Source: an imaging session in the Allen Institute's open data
# Running rouses a group of VIP interneurons, and most share a favourite picture

A mouse is running at a steady 16 cm/s while a photograph flashes on a screen. Running is supposed to switch on the VIP interneurons of its visual cortex, yet they are nearly quiet. The photograph is replaced by another. Over the next seven seconds their calcium signal climbs from 6.5% to 68% above baseline, while speed and pupil barely move. A third photograph arrives and the signal drains away.

That episode is the most striking case of something that recurred throughout this recording. Thirteen VIP cells rose and fell largely together. Their largest swings followed running and arousal, but the screen also helped set their level. Most pictures held the group down, a blank screen released part of it, and one picture was the favourite of ten of the thirteen cells. Although the pictures were fairly new to the mouse, the resting cells already treated them in the way reported for long-familiar ones.

## The circuit and the experiment

VIP cells are inhibitory neurons named after vasoactive intestinal peptide, which they express. Their main targets are other inhibitory neurons, the somatostatin cells, which inhibit pyramidal neurons and also inhibit VIP cells in return. Active VIP cells can therefore lift a brake from the local cortex. Other work shows that locomotion activates them even in darkness (Pakan et al., 2016, eLife). They prefer faint patterns and are suppressed by strong ones, whereas somatostatin cells have the complementary preference (Millman et al., 2020, eLife).

Experience matters too. In mice detecting changes of picture, VIP cells are driven by novel pictures and suppressed by familiar ones. With familiar pictures their activity ramps up when a scheduled flash is left out (Garrett et al., 2020, eLife).

The cells described here lay 175 micrometres deep in the primary visual cortex of a 141-day-old male mouse. They expressed the calcium indicator GCaMP6f and were imaged 31 times a second for 75 minutes. The mouse had learned the change-detection task with a different set of pictures and had met the present eight in three earlier sessions. On this day the water spout was withdrawn, so it simply watched, free to run on a disc.

For an hour, pictures flashed for 0.25 s with 0.5 s of grey between them. Each picture repeated in a series, typically of 12 flashes, before another took over. There were 354 changes and 209 omitted flashes. Five minutes of grey screen came before and after, followed by ten showings of a 30-second film. The mouse was at rest for 70% of the picture hour and ran faster than 5 cm/s for only 7%.

Activity is given as the percentage rise in fluorescence above a quiet baseline (ΔF/F), averaged over the thirteen cells unless stated otherwise. It is an indirect measure of firing, and ratios of activity are not ratios of spike rate. The baseline includes a large background signal, so the percentages understate the true changes and bright cells weigh most in the average.

## Arousal moves the cells as a group

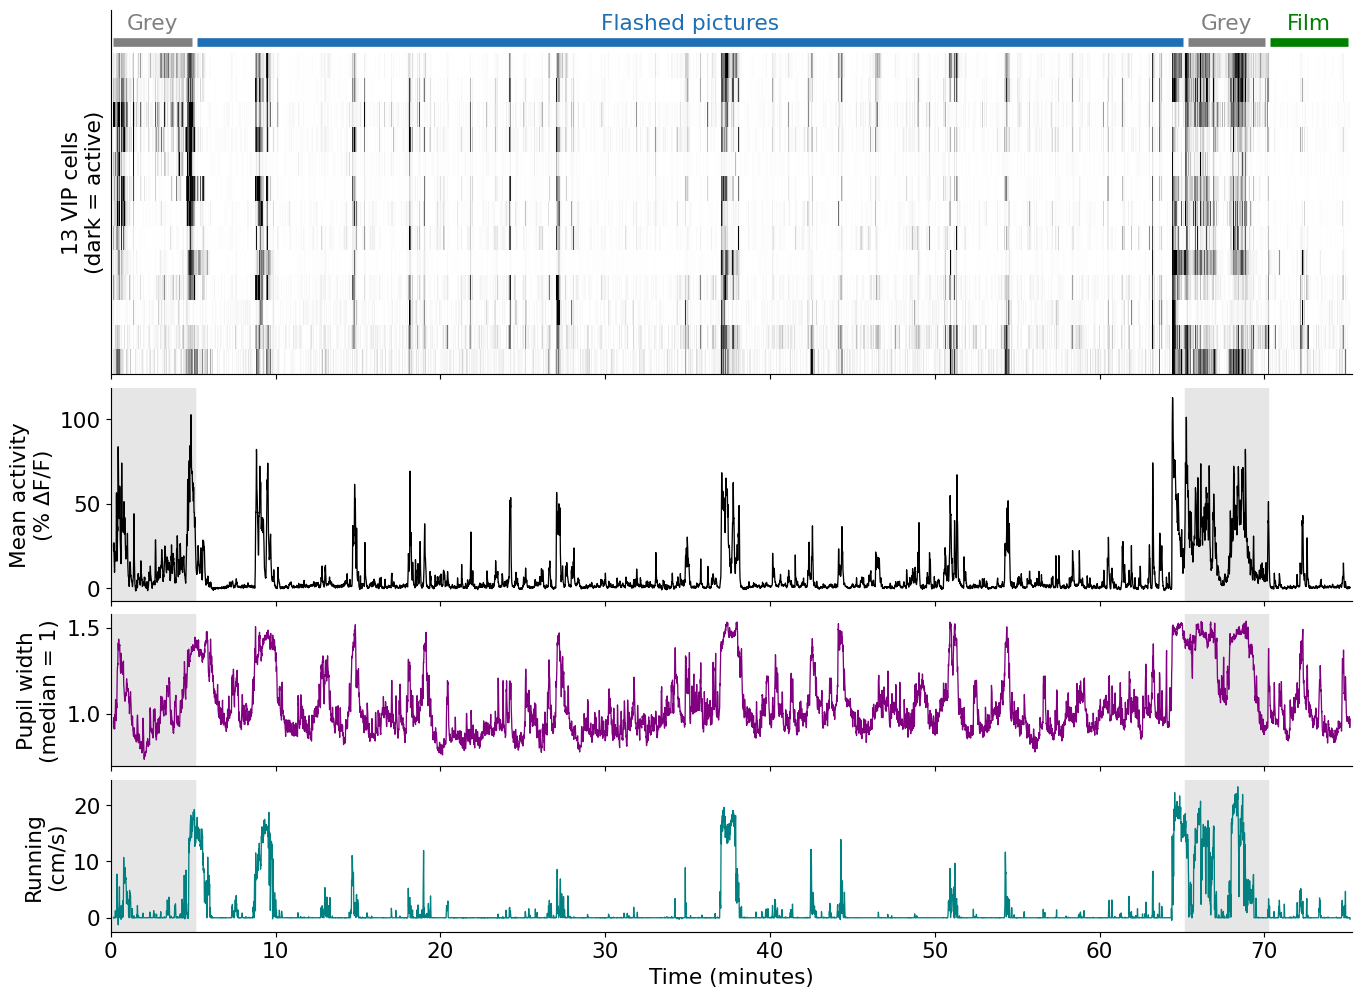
The vertical stripes in the top panel are moments when many cells became active at once. During the picture hour, activity averaged 2.5% at rest and 31% during running. All thirteen cells increased, though four supplied three quarters of the rise. The typical pair of cells had a correlation of 0.53 (0.32 at rest), and one shared pattern accounted for 58% of their fluctuations. Close neighbours were not detectably more alike than distant cells.

The group concentrated its activity into 45 surges above 20%. These filled 8% of the hour but held 54% of the summed signal. Twenty-nine accompanied movement of the disc and typically lasted 6 s. The other sixteen came without locomotion and typically lasted 1.3 s. Most of these began with an omitted flash or during the favourite picture.

Running and pupil size together predicted 44% of the variation in the group's activity in stretches of data set aside for testing. The stimulus sequence predicted 2%. At rest the order reversed: running and pupil predicted nothing, and the stimulus predicted 23%. Bodily state thus explains the large swings, and the screen shapes the smaller ones in between.

Sideways movement of the brain is an unlikely cause, since the running increase persisted between moments with similar tissue displacement. The tissue around the cells brightened only about one-sixtieth as much as the cell bodies. The probable source is a shared arousal input, for which acetylcholine is the usual candidate, though no transmitter was measured here.

## Pictures suppress what a blank screen allows

With the mouse at rest, the cells were most active when there was least to see. They averaged 9.4% in the two and a half minutes of rest on the grey screen, 2.5% during flashed pictures and 1.0% during the continuous film, which came last. Pupil width was nearly the same in all three conditions, at 93 to 96% of its session median.

Part of the group carried this effect. Five cells were at least one and a half times as active in both grey periods as during the pictures. The most extreme averaged 48% on grey and 4.7% with pictures. The film drew almost no repeatable response: in no cell did the average correlation between showings exceed 0.07.

The mouse happened to be running both when the pictures began and when they ended. At the start, activity fell from 65% to 15% while speed stayed between 15 and 17 cm/s, although half of that decline came before the first flash. At the end, activity jumped from 21% to 72% even as the mouse slowed slightly.

The likely mechanism is the known rivalry with somatostatin cells. A large, contrasty scene would recruit them and they would hold VIP cells down. A film, which leaves no gaps for recovery, should do this best. Somatostatin cells were not recorded, so their role here and below is an inference.

## Ten of thirteen cells favour the same picture

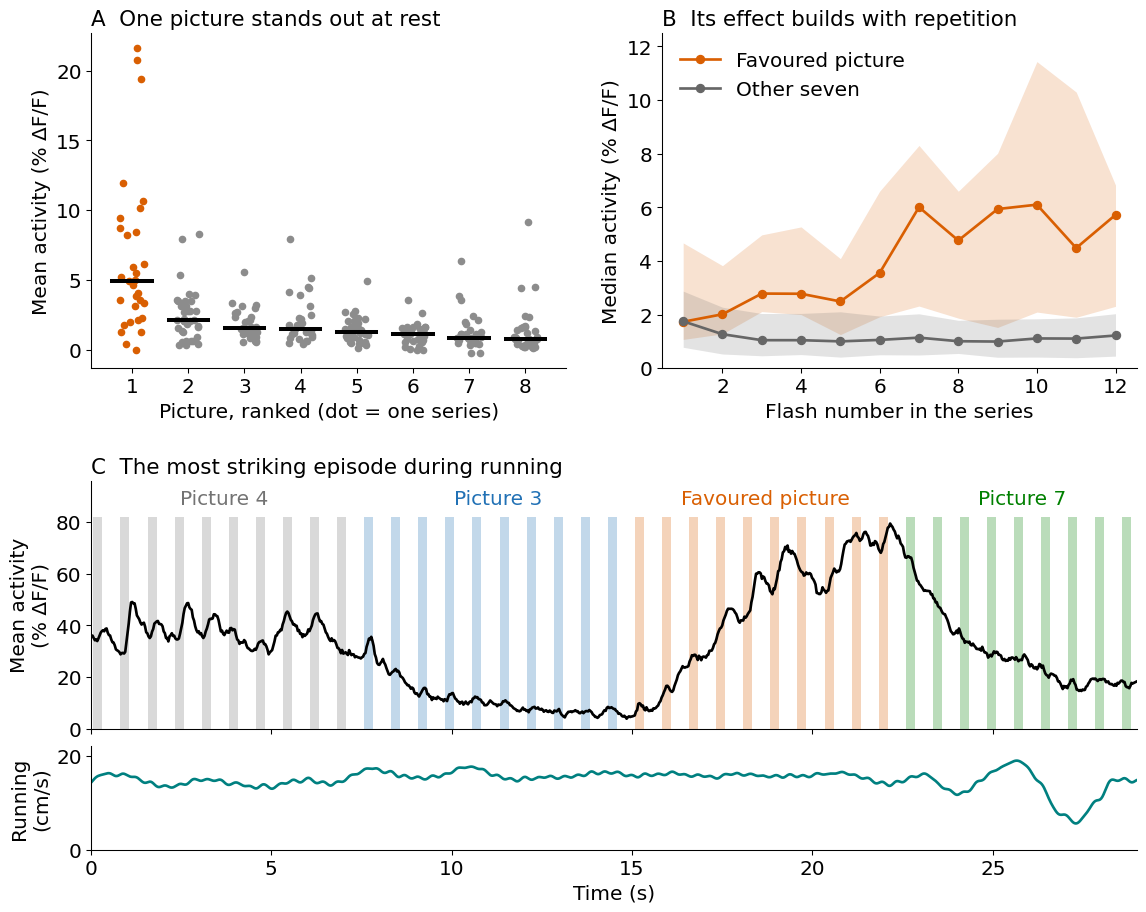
One picture escaped much of this suppression (panel A). At rest, the median activity during its series was 4.7%, against 1.1% for the other seven, a difference far beyond chance across some 260 series. It was the best picture for ten of the thirteen cells, and the same ten chose it in each half of the hour. The picture occupied 13% of the hour, yet 18 of the 45 surges began during it. Shuffling the picture labels 5,000 times never gave any picture so large a share.

The picture did not measurably rouse the mouse. Pupil width, eye position and running speed were indistinguishable from those with the other pictures.

Its effect grew with repetition (panel B, where shading covers the middle half of the observations). Median activity rose from 2.7% on the second to fourth flashes to about 5% on the eighth to twelfth. It increased in 18 of 24 resting series (p = 0.01), with no change in pupil, though less clearly in series free of omitted flashes. No other picture produced a significant build-up. Accumulating calcium may contribute to the slow rise, but VIP responses that strengthen over seconds have also been reported with sustained high-contrast stimulation (Nature Communications, 2022, PMC8873261).

Panel C shows the opening episode, in which activity went from 6.5% to 68% at almost constant speed. All five switches to this picture during running raised activity, by 5 to 43 percentage points. All three switches away lowered it, by 24 to 47 points. Fourteen switches among the other pictures gave anything from a 35-point fall to a 22-point rise. Running was too scarce to rank all eight pictures in that state, and some of the largest surges came with other pictures.

One guess is that the favoured picture has little contrast in the patch of visual space these neighbouring cells serve. It would then recruit few somatostatin cells, and VIP cells could gain the upper hand a little more with each flash. Weaker suppression is probably not the whole explanation, because one cell was roughly twice as active with this picture as on the grey screen. The pictures themselves were not available for inspection, so the responsible feature is unknown.

## A missing flash releases a slow ramp

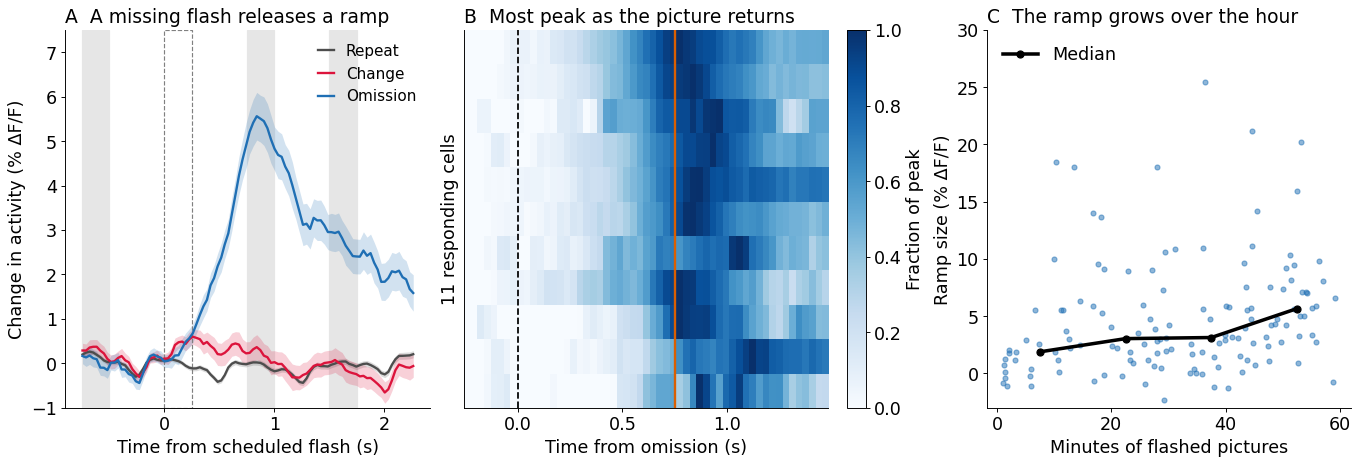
When a flash was omitted, eleven of the thirteen cells increased their activity. Across 135 omissions at rest, the group rose by 4.7% by the time the next flash was due (panel A, where the dashed box marks the scheduled flash). The ramp was often visible on single occasions: 58% of omissions produced a rise larger than that on 95% of ordinary repeats. The surrounding tissue rose only a tenth as much, and the pupil did not detectably dilate.

The cells did not react sharply at the moment the picture failed to appear. Their activity parted from its usual course 0.2 to 0.3 s later and reached half its peak at 0.58 s. It peaked at 0.84 s, about a tenth of a second after the next picture arrived, and then fell. Nine cells reached their half-peaks between 0.52 and 0.65 s, and two lagged at about 0.8 s (panel B, where the orange line marks the picture's return). The finer order was only weakly repeatable, so the cells behaved more like a common swell than a sequence.

Such ramps are typical of familiar pictures, and Garrett and colleagues saw little of them with novel ones. Here they were well developed in the fourth session with these pictures. Rapid familiarisation could explain that, but so could passive viewing by a mostly resting animal. One session cannot separate the two.

The ramp need not be a signal of surprise. At its peak the group stood at about 7%, close to the 9.4% it held on a grey screen where nothing was expected. The cells may have been recovering from inhibition until the next picture interrupted them. Electrical recordings in the same task likewise found that firing in visual cortex ramps straight through the omitted flash (Science Advances, 2025, PMC12094227).

The preceding picture also seemed to matter. The ramp averaged 9.3% in the 14 omissions of the favoured picture and 4.2% in the rest, as expected if that picture leaves less inhibition behind. Single cells fit simple recovery less well. Two overshot to about twice their grey-screen level, while the cell most active on grey reached only a third of its own. The cells that most preferred grey were not reliably those with the largest ramps (rank correlation 0.45, not significant with thirteen cells). Some cells may therefore receive a rebound or extra excitation as well.

## The ramp grows over the hour

An hour of unrewarded repetition did not wear the ramp down. Its median size in successive quarter-hours was 1.9%, 3.0%, 3.1% and 5.7% (panel C of the omission figure; rank correlation with time 0.33, p = 0.0001). The trend held after allowing for pupil size, preceding activity and picture identity. It also survived allowance for resting brightness, which drifted up or down by as much as 45% in single cells, and responses to picture changes did not grow. A general improvement in the optical signal is thus unlikely.

The growth was uneven. The opening minutes, which followed a long run, contributed heavily, and without the first ten the trend was only marginal (correlation 0.17, p = 0.07). Nor was it confined to omissions: resting activity with the favoured picture also started weak and then grew (correlation 0.43).

A tempting guess is that the circuit was still acquiring its familiar-picture behaviour, this time without reward. Garrett and colleagues left open whether passive exposure is enough for that shift. Slow fatigue of the inhibition onto VIP cells, an after-effect of running, or a change of state that the pupil does not reveal could produce the same curve without lasting learning.

## Picture changes hardly register

The event the mouse had been trained to report did little to these cells. At rest, a change of picture added 0.6% to their activity compared with a repeat, about an eighth of the omission ramp. Up to six cells showed an increase, only two or three of them convincingly, and the extra rise was not repeated on the second flash. Much of it came from changes involving the favoured picture. Without those, it shrank to 0.2%.

The pupil showed the opposite pattern. It widened by about 2% after changes and by an insignificant 0.2% after omissions. Some of that widening may be a response to the differing light patterns. Even so, the event that moved the pupil was not the one that moved the cells, which makes general arousal a poor explanation for the ramp. A change probably has little effect because it usually swaps one suppressive picture for another.

Two of the faintest cells were the exceptions to the omission response. One showed no clear ramp but responded to changes. The other followed running and pupil size, as much of the group did, but showed no convincing response to anything on the screen. It barely stood out from the surrounding tissue, so its visual responses may simply have been too dim to detect.

## State changes when in the cycle the cells are active

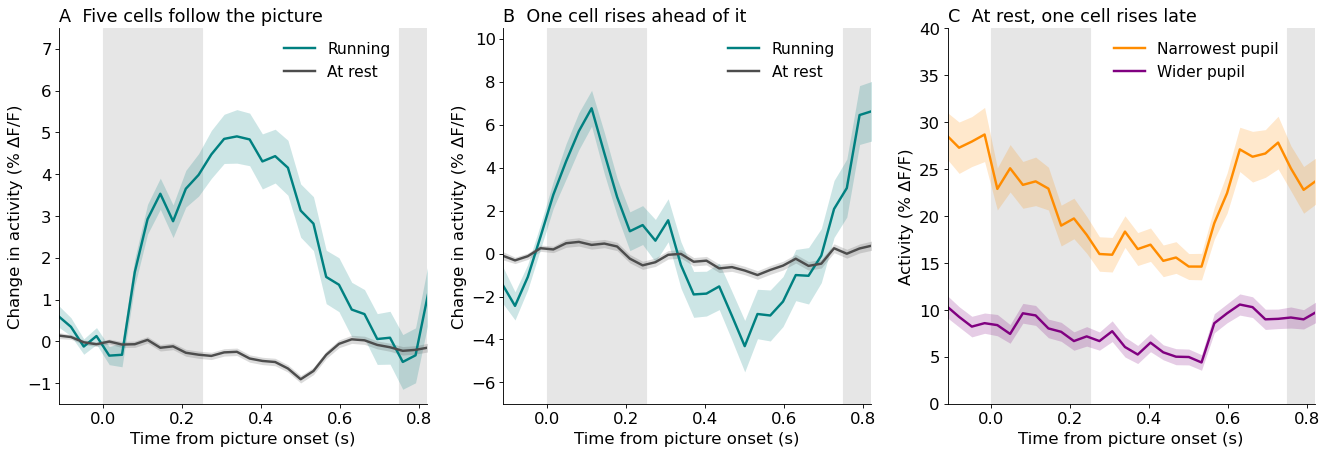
At rest, no cell was promptly excited by the average repeated flash (grey bands mark the picture). During running, five cells clearly were, and two more weakly. The five began to rise within about 0.1 s and peaked at 0.3 to 0.5 s (panel A). Their response averaged 4.3% during running and −0.3% at rest. Excitation by pictures, the pattern associated with novelty, was therefore still available to part of the group. Arousal probably brings the cells close enough to threshold for an otherwise ineffective visual input to make them fire.

Another cell kept the opposite schedule during the same runs (panel B). It climbed by 6.6% in the quarter-second before each picture, peaked 0.1 s after the picture appeared, and then dropped. This was also the cell with the most activity on grey and the largest omission ramp. Picture-driven and picture-suppressed VIP cells thus worked side by side, with the same pictures and the same history.

One of the five picture-following cells switched schedules when the animal rested (panel C). With the picture that ranked second for the group, it produced an abrupt rise that began about 0.3 s after the picture had vanished, was complete in about 0.1 s, and faded through the next flash. This late event measured 11.5% when the pupil was in its narrowest quarter and 5% when it was in its wider half. The relation held across 36 separate series (rank correlation −0.47). Two other pictures evoked smaller versions, and a second cell showed a weaker event at the same delay.

A sharply timed event that favours low arousal and particular pictures looks like a rebound from inhibition. Familiar stimuli are known to set off roughly 5 Hz oscillations in mouse visual cortex (Journal of Neuroscience, 2021, PMC8018737), and the cell may be firing on one such wave. This is a guess that would need voltage recordings to test.

## What this adds up to

In this patch of cortex, VIP activity behaved like a balance between a shared arousal drive and a visual suppression that varied from picture to picture. The balance shifted over about a second when a flash was missing, over several seconds when the favoured picture repeated, and apparently over the hour as well. If these cells disinhibit their neighbours as VIP cells do elsewhere, then running does not deliver a fixed boost to visual cortex. The boost would depend on what that part of the cortex is looking at.

The evidence comes from thirteen correlated cells in one mouse on one day, with only about four minutes of brisk running during the pictures. Cells too quiet to be seen were missed. The measured timings and sizes describe this group, while the wiring proposed to explain them rests on other work.

